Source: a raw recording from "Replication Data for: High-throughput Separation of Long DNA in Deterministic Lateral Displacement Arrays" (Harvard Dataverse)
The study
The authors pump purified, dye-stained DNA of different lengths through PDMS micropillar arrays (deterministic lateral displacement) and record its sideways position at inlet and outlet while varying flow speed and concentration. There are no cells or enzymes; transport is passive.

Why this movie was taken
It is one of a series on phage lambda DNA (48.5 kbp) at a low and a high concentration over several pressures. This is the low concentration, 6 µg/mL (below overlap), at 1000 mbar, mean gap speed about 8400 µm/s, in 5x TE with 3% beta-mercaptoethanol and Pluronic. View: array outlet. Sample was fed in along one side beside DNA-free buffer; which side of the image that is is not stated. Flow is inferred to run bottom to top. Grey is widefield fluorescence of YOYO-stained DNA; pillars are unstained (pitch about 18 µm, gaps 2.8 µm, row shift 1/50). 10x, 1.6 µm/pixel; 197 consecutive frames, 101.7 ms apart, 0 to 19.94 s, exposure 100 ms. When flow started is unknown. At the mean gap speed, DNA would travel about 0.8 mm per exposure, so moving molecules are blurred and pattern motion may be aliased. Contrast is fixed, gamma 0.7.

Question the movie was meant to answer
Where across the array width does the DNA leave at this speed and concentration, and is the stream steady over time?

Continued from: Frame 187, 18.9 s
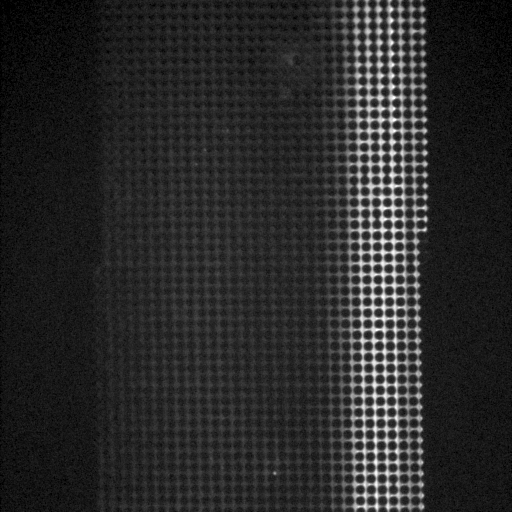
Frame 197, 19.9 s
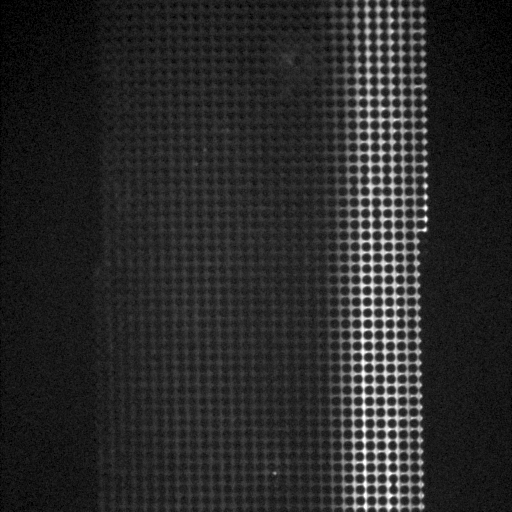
The DNA completes one more cycle of re-sharing and ends the recording without settling. The core at 18.9 s evens out by 19.1 s, and by 19.2 s the heaviest lane lies nearer the wall. By 19.4 s the load has jumped about three lanes inward, crowding the lanes beside a fairly steep border from the upstream end to past mid-view while wall-side lanes dim. That border-loaded state soon relaxes: one dominant lane remains at 19.6 s, neighbouring lanes share its load by 19.7 s, and by 19.9 s several lanes form a broad core with a graded skirt.

Over 20 s, DNA therefore always leaves against the same sidewall, mostly within about seven or eight columns. Each lane's load fluctuates by about 13%, the total by only about 5%, and the pattern is largely forgotten within 0.2–0.3 s. Recurrence without net drift points to ongoing upstream disturbance rather than start-up. On average the stream crosses the tilted columns straight, so bumping is largely absent in this view. Elastic stress from stretched coils remains plausible for the switching, but this movie cannot exclude a wavering feed or, without the feed side, measure net displacement over the whole array.

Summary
Pressure carries stained lambda DNA through the pillars. At rest its coils should be large enough to be bumped along the tilted columns, but at this speed shear probably stretches them. Throughout the 20 s, DNA leaves as a band about seven or eight columns wide against one sidewall. On average this band runs straight across the tilted columns, slipping about three-quarters of a lane over 38 rows, as undisplaced transport predicts. Its load keeps moving among lanes: it gathers into central cores (2.8, 4.1, 13.5, 16.1 s), loads the border lane (4.8, 13.1, 19.4 s) or fills a more even, crisp-edged band (14.0, 17.9 s). New patterns mostly enter upstream and travel at about 4 mm/s, crossing the view in roughly 0.2 s; objects streaking through the buffer reach 3.6 and 3.1 mm/s. Profiles recur without net drift, and diffusion is too slow to cause them. Elastic waves are known from similar arrays, but in DNA about four times above overlap, near 400 µg/mL (PMC10893274). Here elastic stress is possible, but a wavering feed would look similar.

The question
The movie answers it partly. The exit position is clear: DNA leaves against one sidewall in roughly the outer quarter of the array, peaking on average near the fifth column, with a variable dim skirt beyond. The stream is steady in its exit side but not in its profile: each lane varies by about 13% while the total varies by about 5%, and a pattern is largely lost within 0.2–0.3 s. Its peak sits in the border lane upstream at 4.8 s, in one dominant lane downstream at 11.7 s and across several lanes at 19.9 s, and its inner edge moves by one or two columns. The unknown feed side prevents measuring net displacement over the array, and the 100 ms exposure hides faster fluctuations. No dominant rhythm was found.

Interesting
1. DNA runs straight across the tilted columns and fills the new lane at the wall step at once, so it is hardly bumped here. Straight transport also explains why crisp edges fade within the view (14.1, 15.5, 18.4 s): a tilted border lane loses about a fiftieth of its load per row. Fairly sure of the path, if the inferred flow direction is right; unsure that stretching is the cause. Test: track single molecules at low and high speed, beside rigid beads.

2. High speed may not be needed for the switching. Companion low-concentration recordings at 500 and 200 mbar (concentration inferred for the latter) show lane fluctuations of similar size that travel more slowly, at about 2 and 0.6 mm/s. At 200 mbar the band lies about three columns further from the wall. This favours an upstream or feed source over a speed-triggered instability. Moderate confidence, as DNA may be stretched at all three speeds. Test: kilohertz imaging at inlet and outlet together, with passive dye in the sample.

3. A bright body in the buffer creeps at 12.1–12.2 s, then accelerates to 3.6 mm/s, keeping to one tilted lane for some 44 rows while the DNA stream runs straight. It may be a clump large enough to be bumped. Low confidence, as it could be other debris. Test: filter the sample, or add DNase with magnesium exceeding the EDTA.

